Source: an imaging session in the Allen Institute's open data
# A motor cortex neuron that brings water closer and falls silent while the mouse drinks

For twelve minutes, one neuron in a mouse's motor cortex controlled a water spout, and it brought the spout to the mouth on 46 of 53 trials. The neuron seemed made for the job. It produced 64 bursts of activity while the spout was on its way and none during steady drinking.

Yet much of this was in place from the start. The cell already fell quiet during drinking while other neurons were in control. Misses became rarer, but the cell was no more active during the spout's travel at the end than at the start. Much of that travel came from measurement noise, which turned a weak neural signal into a winning one. The clearest change was that the mouse spent less time drinking. The session shows how a few cells in upper motor cortex switch off and on as a reward is consumed, and how that alternation can pass for a skill.

## The circuit and the experiment

Layer 2/3 of motor cortex is a locally interconnected network that combines sensory, thalamic and frontal input and passes it to the deeper output layers. A brain-computer interface lets an experimenter choose one of its cells, the conditioned neuron, and make reward depend on that cell alone. In published work with this task, mice raised the chosen cell's activity within tens of trials, more than that of its neighbours, and local connections changed with learning (Daie and colleagues, 2026, preprint).

Here, twelve hand-picked cells were imaged about 19 times a second, roughly 125 micrometres deep in the primary motor cortex of a head-fixed, twelve-week-old female mouse. She carried the red calcium indicator jRGECO1a in cortical neurons (a Thy1 line; see Dana and colleagues, 2018). She had also been injected to label noradrenergic axons from the locus coeruleus. The twelve signals, however, came from patches the size of cell bodies and varied largely independently. They are treated as cortical neurons, probably excitatory, and they say nothing direct about noradrenaline.

Each trial began with a sound, with the spout out of reach. Whenever the conditioned neuron's fluorescence exceeded a threshold, the spout could step forward, and brighter signals made it step more often. Eleven steps, about 7 millimetres, had to be completed within ten seconds. This period of travel is called the approach below. A lick then released water. Two other cells had each been tried for about a minute before the main cell took over.

The protocol also scheduled about two seconds of blue light, starting 1.4 seconds after water or straight after a miss. Whether it was delivered is not recorded, and the responses to water described below began before it.

Activity is given as a percentage change from resting fluorescence. A "burst" is a calcium transient that clearly exceeds the noise; the number of spikes in it is unknown. All measurements come from this one session in one mouse.

## The conditioned neuron fires until the mouse drinks

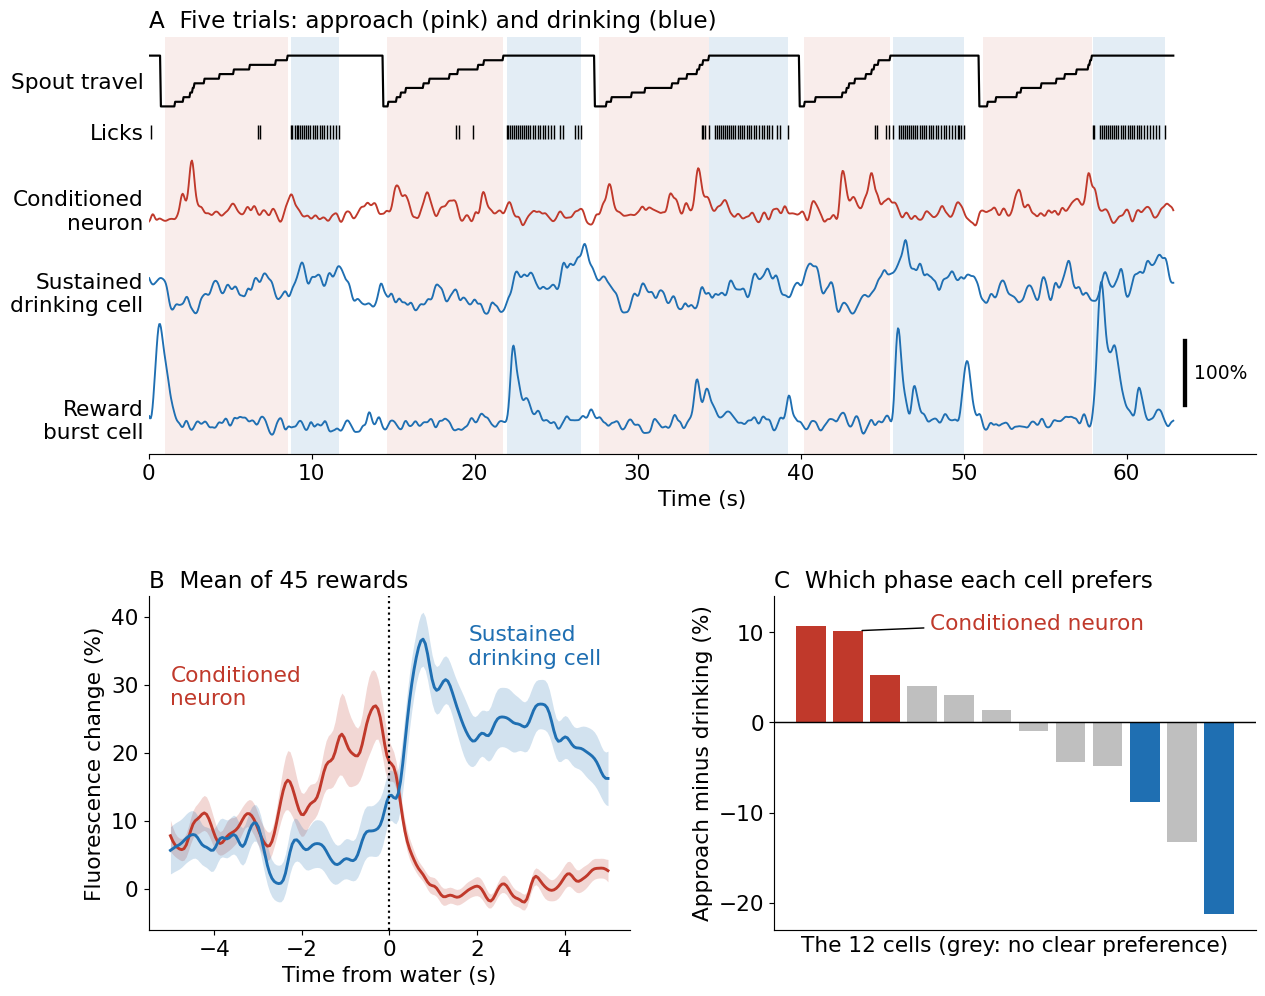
The conditioned neuron burst 9.6 times a minute during the approach. It started slowly, at about 3 bursts a minute in the first second after the cue, and reached about 14 a minute in the third second. Once water arrived, its fluorescence returned to rest within a second (panel B). In 158 seconds of steady drinking it produced no clear burst, where about 17 would be expected if its activity ignored the task.

The rise just before water in panel B is partly guaranteed, because activity is what completes a trial. The long silence afterwards is not. The next trial did wait for the cell to be quiet, but only for a fifth of a second, and not until four to five seconds after the water.

The contrast preceded the cell's turn at the controls. On all five rewarded trials run with the other two cells, this neuron was 15 to 25 percentage points brighter during the approach than during drinking. In its own block the difference was 10 points. It may have been chosen because it behaved this way, and its history on earlier days is unknown.

The cell did not need an approaching spout, however. In about a minute of pauses, with the spout still and no lick for at least a second, it burst about ten times, as often as during the approach. Those bursts came late in the block, when the pauses were longest. Missed trials gave a mixed picture. The cell produced no bursts in the 28 seconds after its own seven misses, but it had been so quiet on those trials that only about one was expected. After the two misses recorded under another cell's control, its activity rose.

The firmest feature is therefore the silence during drinking. One guess is that drinking recruits local inhibition that holds the cell down. Another is that the cell is driven by a posture, or by small limb or whisker movements, that stop when the mouse settles to drink.

## Its neighbours divide the trial between them

The conditioned neuron was not alone (panel C above). Two other cells preferred the approach, by 11 and 5 percentage points, although they did not control the spout. They too were active in the pauses. Two preferred drinking, by 21 and 9 points. Each of these five preferences was well beyond chance (p < 0.01). The remaining seven cells leaned weakly or inconsistently.

Even without the conditioned neuron, one second of activity from the other eleven cells identified the phase correctly 77% of the time in trials not used to work out their preferences. Chance was 50%.

These groups were loose. The typical correlation between two cells was 0.08, and the conditioned neuron's closest partner, one of the other approach cells, reached only 0.24. The cells seem to share a slow signal about what the mouse is doing, while the timing of each burst remains mostly private. Common input from outside the local circuit could produce this, as could weak connections among similarly tuned cells.

A general brightening of the tissue would not push cells in opposite directions, and the least active cell differed between phases by only one point. The brain shifted sideways by about 0.2 micrometres during drinking, and allowing for that left at least 85% of each preference intact. Each step of the spout also shook the signals by a few percent, at about 11 cycles a second. This vibration is too fast and too small to resemble a burst.

## Noise turned weak activity into reward

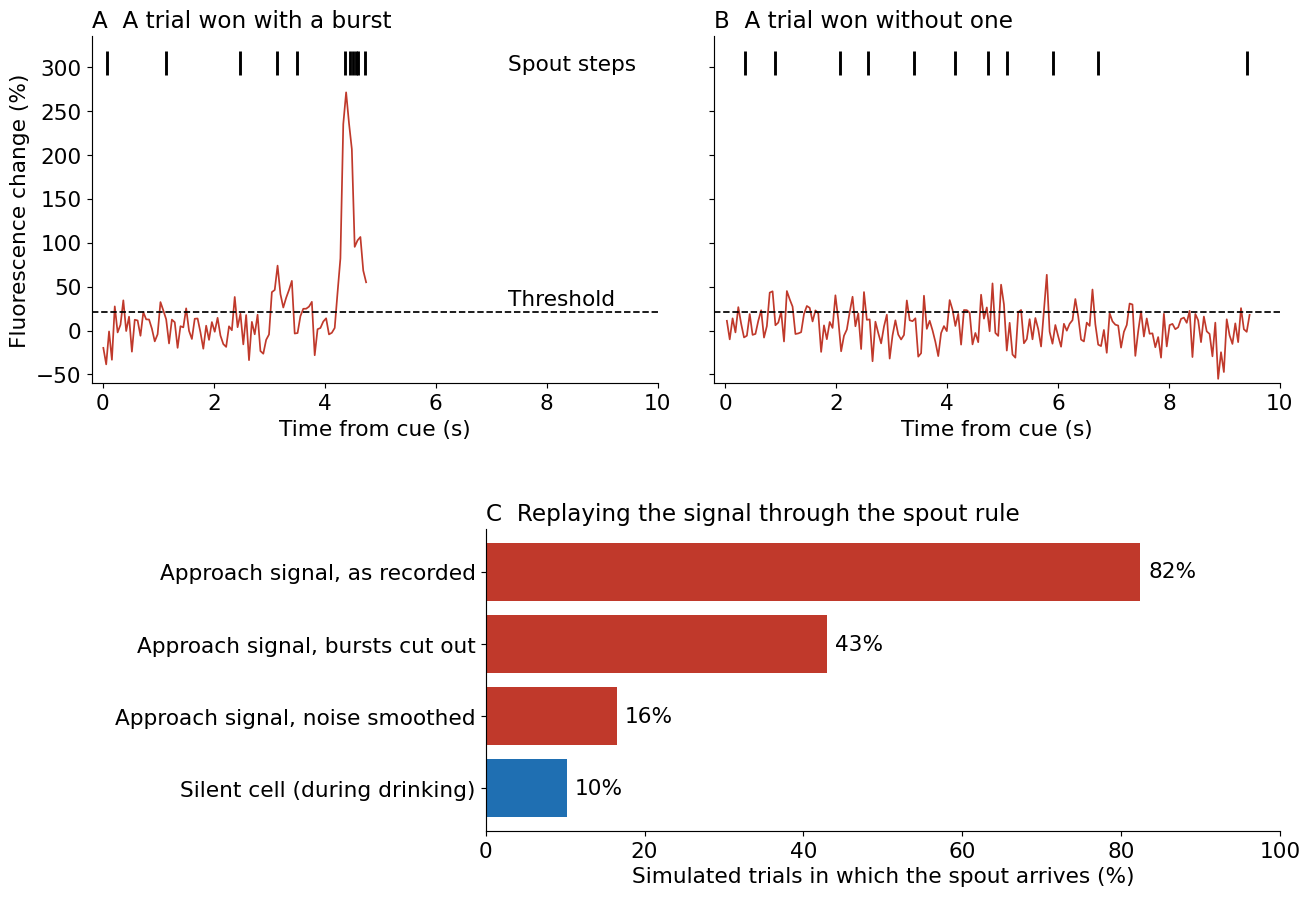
The threshold for moving the spout lay 21% above the conditioned neuron's resting fluorescence. The frame-to-frame scatter of that fluorescence was 20%, and it behaved like the random arrival of photons. Even when the cell was silent, one frame in seven crossed the threshold. A single bright frame could move the spout about 0.1 seconds later.

The mouse therefore met two kinds of progress. A large burst delivered a quick run of steps (panel A), and trials with larger peaks ended sooner (rank correlation −0.74). Between bursts the spout kept creeping forward (panel B). About 62% of the steps fell outside bursts, and seven of the 46 successful trials contained no detectable burst.

The contributions can be separated by replaying the cell's signal through a reconstruction of the spout's rule, which reproduces the real outcome on 51 of 53 trials (panel C). The signal from the silent cell earned about eight of the eleven steps and succeeded on 10% of simulated trials. The approach signal with its bursts removed succeeded on 43%, because it still sat about 5% above rest. The full approach signal succeeded on 82%. When its noise was reduced by averaging over three frames, with the threshold unchanged, success fell to 16%.

So at this threshold both the neuron and the noise were needed. Noise carried the spout most of the way, and a modest lift in activity made the difference between nearly always failing and usually succeeding. The lift between bursts probably reflects isolated spikes too small to resolve, although light from surrounding nerve fibres could contribute.

This arrangement may matter for learning. To strengthen the right cell, the brain presumably needs feedback that follows that cell's activity. Here most steps followed no distinct neural event, and the cell's existing habits already earned water on most trials. It is a guess, but a reasonable one, that the circuit had both a blurred teaching signal and little reason to change.

## The neuron started earlier as drinking faded

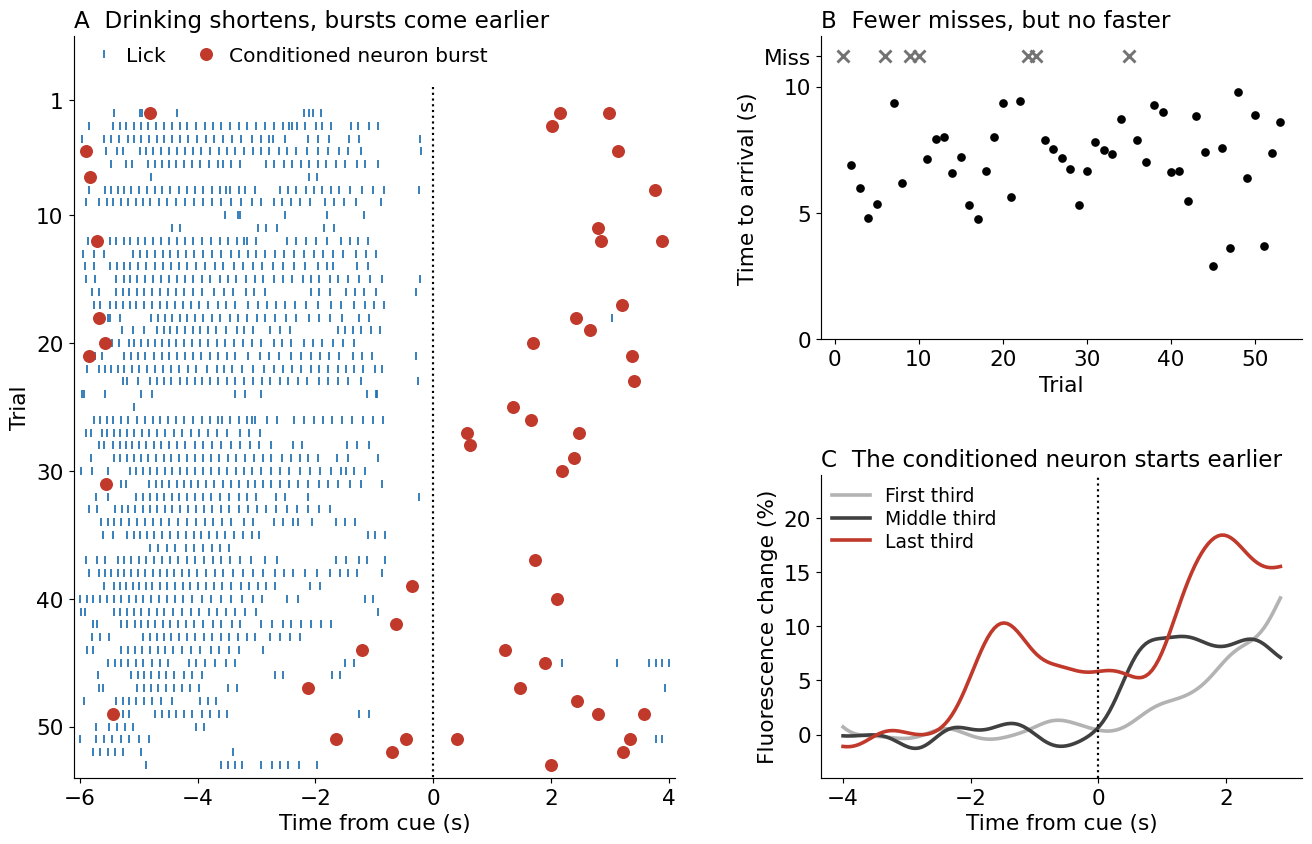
Misses did become rarer. The spout arrived on 14 of 18 trials in the first third of the block, 15 of 18 in the second, and all 17 in the last. With so few misses, the improvement is borderline (p = 0.05 between halves). Trials did not get faster: their median lengths were 7.0, 7.8 and 7.4 seconds (panel B). The conditioned neuron's mean activity during the approach was 13%, 10% and 13%, and its burst rates were 11, 9 and 9 a minute.

Its timing did appear to change (panel C). Activity in roughly the first three seconds after the cue rose from 4% to 8% to 12%. Taken alone, that looks like a neuron learning to answer the cue. But by the last third, activity in the two seconds before the cue had also risen, from zero to about 7%, mostly on a handful of trials. The step up at the cue showed no trend across the block.

Meanwhile the mouse seemed to be losing interest in the water, probably through satiety (panel A). Between the first ten rewards and the last ten, she went from 28 licks per reward to 12, and drinking bouts shrank from 4.7 to 2.3 seconds. Her tongue kept its rhythm of about seven licks a second; she simply stopped sooner. She left the final reward uncollected.

Shorter drinking widened the pause before the next cue from 1.0 to 3.6 seconds, and the conditioned neuron began to fire in that pause. Seven bursts occurred there, all in the last third, between 1.1 and 4.4 seconds after the last lick. Early in the block the cell had to emerge from the drinking state after the trial had begun. Late in the block it had a head start.

Release from drinking is thus a plausible cause of the earlier firing. Learning remains possible, since the middle third showed earlier activity after the cue with none before it. Practice and satiety advanced together, and neither clearly predicted the rise after the cue once the other was taken into account.

The gain in successes, 22 percentage points, is close to the published average of 23 over 40 trials (Daie and colleagues, 2026). In that work, however, trials also shortened by about 0.9 seconds, and the conditioned neuron gained activity mainly late in the trial. Neither was evident here.

## Water brings a brief response and then a sustained one

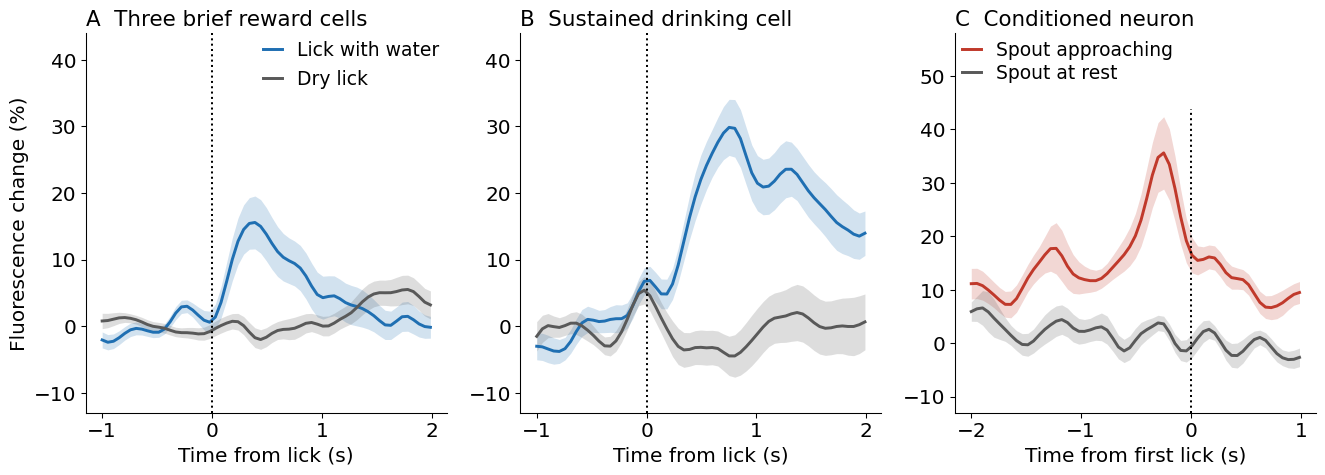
As the approach cells fell quiet, at least four other cells responded to the rewarded lick. They included the two that preferred drinking. Three responded briefly, peaking 0.25 to 0.4 seconds after the water at average amplitudes of 9% to 22% (panel A). These averages hide unreliable cells. The two strongest burst within a second of only 11 and 13 of the 45 rewards, against about four expected by chance. Neither could report every reward on its own.

The fourth cell was slower and steadier (panel B). It rose after 37 of 45 rewards, peaked 31% higher at 0.8 seconds, stayed up through the bout and declined when licking stopped. Its initial response was as large for the last ten rewards as for the first ten, 27% against 28%, although the mouse drank for half as long. It appears to follow the act of drinking more than the desire for water. Its signal was also among the most sensitive to vibration, so a contribution from brain movement in depth cannot be excluded.

Touching the spout was not enough. After 65 dry licks, the same four cells changed by only −4% to +2%. Dry licks did not lead into sustained licking, however, so the trigger could be the water, the click of the valve, or the start of rhythmic tongue movement and swallowing.

Reward responses in both pyramidal cells and interneurons of primary motor cortex are known from other work (Lee and colleagues, 2022). The two time courses here suggest two inputs: a short signal that something has arrived, and continuing feedback from the mouth. That division is an interpretation, since neither input was recorded.

## A burst before the lick need not be a command to lick

On 43 trials the tongue touched the spout before it had finished its travel. The conditioned neuron peaked at 36% a quarter of a second before the first touch (panel C above). A burst closely preceded 35% of these touches, against 14% of random moments in the approach. No other cell showed a comparable peak. In motor cortex, such a lead would ordinarily suggest a movement command.

The interface offers another route. A burst moves the spout, and the moving spout comes within reach of the tongue. First touches never occurred before the sixth step, and they typically came 0.23 seconds after the latest step. The same moment after the same step in other trials was preceded by a burst almost as often, 32% of the time, so the steps alone can account for the lead.

When the spout was at rest, the link disappeared. None of 24 licking bouts that began then was preceded by a burst, although about half were resumptions of drinking, when the cell is silent anyway. Conversely, 11 bursts occurred with the spout parked within reach and the mouse not drinking, and none was followed by a lick within a second, though she was less eager by then. Together these observations suggest that the neuron led to the touch by way of the machine. Licks that missed the spout went unrecorded, so a link to the attempt itself remains possible.

## Bursts are rare, and some cells spend them all at once

Apart from the sustained drinking cell, whose signal fluctuated continuously, the cells were quiet most of the time. The other eleven produced 507 bursts, at 0.8 to 6.4 a minute per cell, with a median of 4. A typical burst raised fluorescence by 66% and lasted about 0.6 seconds at half its height. One in ten exceeded about 180%. The typical cell was detectably active 6% of the time, and for 57% of the recording none of the eleven was.

Occasionally they came on together. Four or more were active in 1.6% of frames, six times the rate expected of independent cells. About half of those frames fell in just two trials.

The cells differed sharply in how they spread their activity. One, small enough that it could be a dendrite, put 75% of its detectable activity into just five of the 53 trials, in surges lasting several seconds and reaching about 620%. Its largest surges came in those same two trials, and the image moved sideways by less than a micrometre during them. Several neighbours joined in, but the conditioned neuron did not. Rare body movements or spells of arousal are plausible causes; neither was measured.

The conditioned neuron lay at the other extreme, with only 21% of its activity in its five busiest trials, the most even spread of the twelve. The task itself imposes some of this evenness, because an approach ends as soon as the cell has been active enough. It also pays only once per trial, so it favours a cell that fires a little on nearly every approach.

## What the session leaves open

In this small patch of cortex, activity passed from one set of cells to another when the mouse began to drink. The interface drew on the first set, and as drinking shortened, probably through satiety, the conditioned neuron had more time in which to fire.

Twelve selected cells cannot give the proportions of these types in the cortex. The mouse sat in a tube, with no record of running, limb movement or pupil size, so what the approach cells represent is unknown. The most telling next experiment would film the animal while moving the spout and giving water independently of the neuron. If the cell fired whenever the mouse was not drinking, its apparent skill would be its ordinary activity, interrupted by reward.

